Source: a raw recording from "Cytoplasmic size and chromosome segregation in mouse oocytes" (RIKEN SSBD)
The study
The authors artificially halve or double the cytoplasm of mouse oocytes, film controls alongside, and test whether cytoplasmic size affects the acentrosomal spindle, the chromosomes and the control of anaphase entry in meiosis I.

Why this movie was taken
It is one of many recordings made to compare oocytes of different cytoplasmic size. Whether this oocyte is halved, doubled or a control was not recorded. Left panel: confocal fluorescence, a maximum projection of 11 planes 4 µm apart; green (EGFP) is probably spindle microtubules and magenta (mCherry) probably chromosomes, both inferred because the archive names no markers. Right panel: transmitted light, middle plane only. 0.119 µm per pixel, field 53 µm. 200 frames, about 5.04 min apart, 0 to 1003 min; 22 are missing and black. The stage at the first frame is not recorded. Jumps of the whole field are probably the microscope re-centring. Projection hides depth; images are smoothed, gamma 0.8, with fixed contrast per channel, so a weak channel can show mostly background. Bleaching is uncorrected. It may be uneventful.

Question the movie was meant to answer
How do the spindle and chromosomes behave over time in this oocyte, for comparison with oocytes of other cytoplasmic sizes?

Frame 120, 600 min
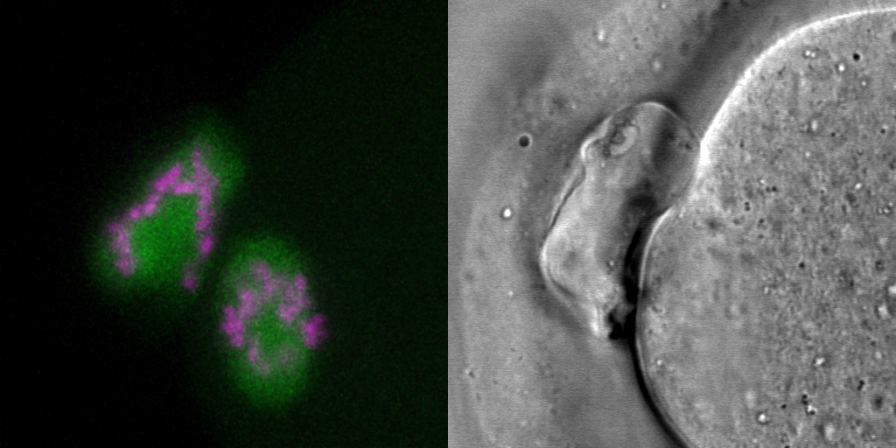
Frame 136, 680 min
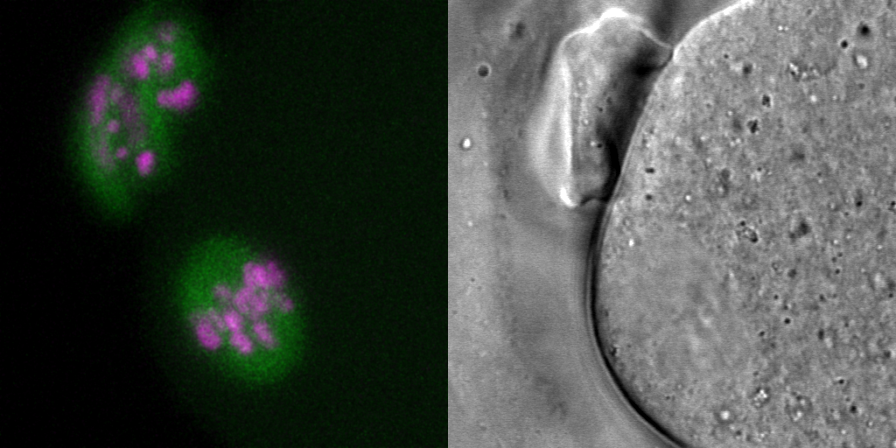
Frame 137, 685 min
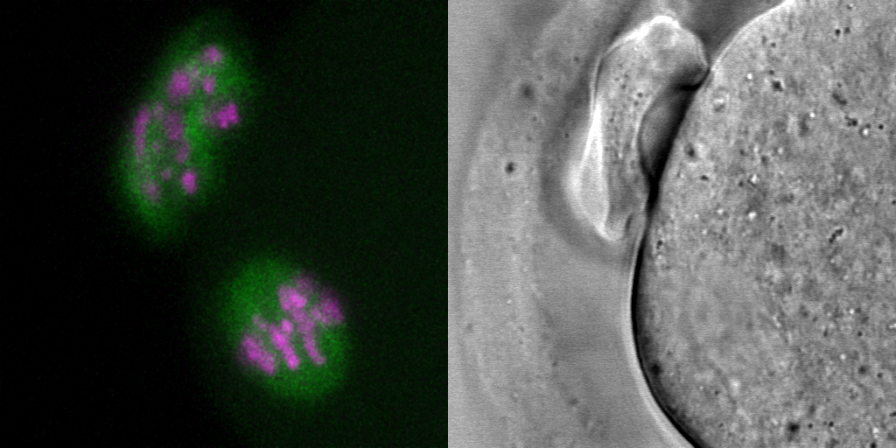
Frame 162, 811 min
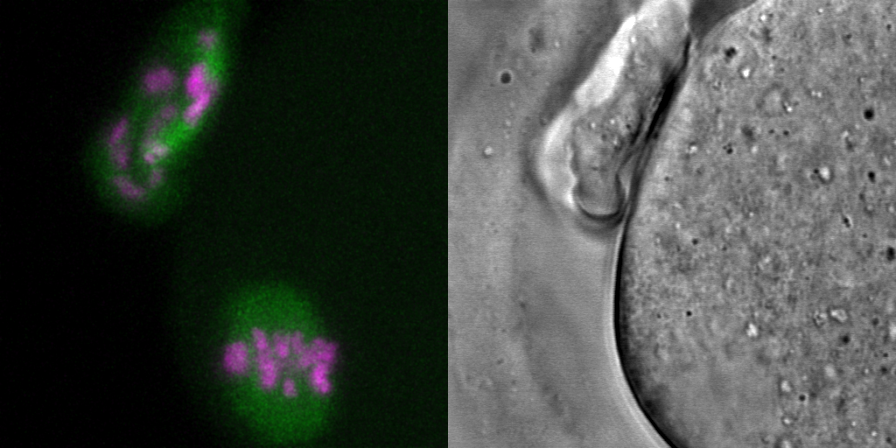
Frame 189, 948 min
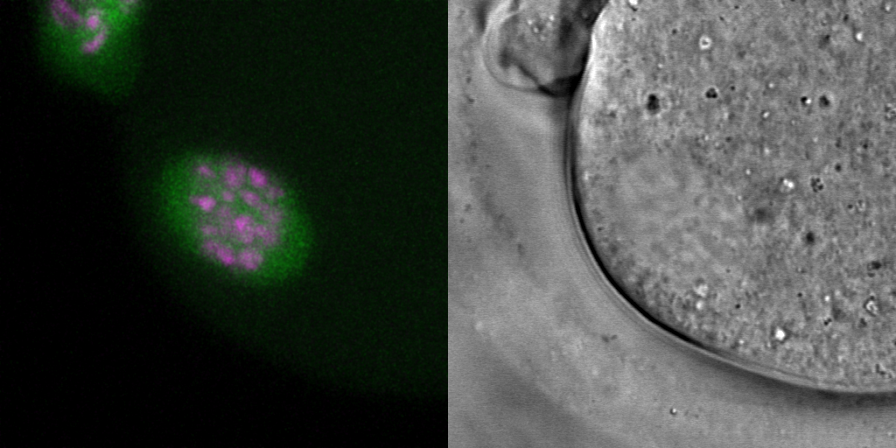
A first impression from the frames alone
A thin chromatin band curves round a reporter-poor space in the polar body. Seen: at 716 min part of the polar body's chromatin forms a thin, smooth arc along the outer side, unlike the clumps elsewhere. At 771 min the arc and inner clumps enclose a space a few µm wide that is dim in the microtubule reporter; a similar dim space remains at 801-811 min, when the arc is breaking into shorter pieces. Known: this reporter was excluded from the intact nucleus at the start. Inference: the chromatin may line a vacuole or organelle cluster, or an abortive nucleus-like compartment, or be stretched between the cortex and local microtubules. The earlier notes mention the band but not the enclosed dim space.

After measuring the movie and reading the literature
Chromosome arc in one mouse polar body
In the first polar body of one mouse oocyte, and not by eye in the one other polar body followed for hours, some of the chromosomes lay for over an hour in a thin arc along the outer edge beside an area of weaker microtubule signal, and the flattened images cannot show whether that area is a real compartment.

The tests that would settle this finding could not be run: single z-planes to show whether the arc is continuous and the space a volume, and envelope or membrane markers to show what the space is. A maximum projection of planes 4 um apart could join separate dyads into an arc, and could make or hide an enclosed gap. Smoothing broadens the widths.

What is seen is in one polar body. After the first meiotic division it is flattened and folded and its chromosomes scatter. Some gather along the side away from the oocyte from about frame 136 and form a thin arc at 143-155. In the 12 frames where it can be separated it is 13.4-16.4 um long and carries 17-23% of the projected chromatin signal. Its lower part often shows two parallel lines 1.4-2.1 um apart, suggestive of paired sister chromatids, although that test used horizontal rows and had no control. Gaps appear at 156, 157, 160 and 162, yet neighbouring frames look continuous, so simple break-up is not shown.

The dim space is weaker than described. Before 155 its darker part fades or stays flat to the edge facing the oocyte in 9 of 9 frames measured, with only small shallow closed dips around. At 771 min it is not an enclosed space a few um wide. At 156-162 a closed minimum is present in 7 of 7 frames, 11-30% below its rim and among the darkest interior points. But it is about three times as bright as oocyte cytoplasm, and dips of similar depth occur at frame 137 elsewhere in this polar body and, up to about 17%, in the control polar body.

My preferred account, at about 60%, is a row of a few condensed dyads near the cortex, with thinner or microtubule-poor cytoplasm between them and the central bundle. Several measurements go against parts of it: reporter on the arc is below the interior median, arc-to-space contrast nearly disappears at 155-158, and fewer units are visible than the signal share suggests. Stretched chromatin, a vacuole or an organelle cluster remain possible. Cause and mechanism are untested.

One of the three other movies follows a polar body for hours, and by eye it has no such arc, so the count is 1 of 2 polar bodies. No link to cytoplasmic size can be drawn. The nearest paper opened, PMC7253481, uses similar reporters on oocyte spindles; nothing in its passages concerns polar-body chromatin. Ten searches of titles and abstracts found no such arc, but the source paper itself was unread.

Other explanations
Stretched chromatin of one or two dyads, about 22%. For: 13-16 um long, thin, returns to a continuous look, few visible units. Against: 17-23% of projected signal, itself biased upwards. Vacuole or organelle cluster, about 10%. For: closed minimum in 7 of 7 frames at 156-162; some rounded outlines in the lower lobe in transmitted light at 145, 156 and 160, which I read as lobes or folds but did not measure. Against: bay earlier, similar dips elsewhere without an arc. Projection joining dyads of different depth, about 5%. Against: coherent shape for over an hour. Nucleus-like compartment, about 3%. For: curved chromatin round a space. Against: chromatin stays rod-like; no envelope marker.

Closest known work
Nearest opened: PMC7253481 (passages only), same laboratory, mouse oocytes with EGFP-Map4 and H2B-mCherry. Same: reporters probably, and live imaging through anaphase I. Differs: the passages treat spindles in the oocyte, with nothing on polar-body chromatin. PMC3179692 (opened): mouse polar body extrusion; only its abstract matched, calling polar bodies designed for apoptosis. PMC4963123 (not opened): beta-tubulin and RGS2 in polar bodies. Left as new: the arc shape in one polar body, as description only.

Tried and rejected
Segmentation merged the arc with clumps in 136-144, 148 and 159-165, so sizes come from 12 frames. Ridge tracing jumped between clumps and gave similar lengths in the control polar body. The row test in a check picked points outside the arc at 155-158, so those rows are not used. Nuclear exclusion was too weak in projection to serve as a positive control (about 10 against 11-12.5). The last search had no allowance left. Not possible with these files: single z-planes, lamin, membrane or DNA dyes. Not done: perpendicular profiles and a single-rod control for the two lines.

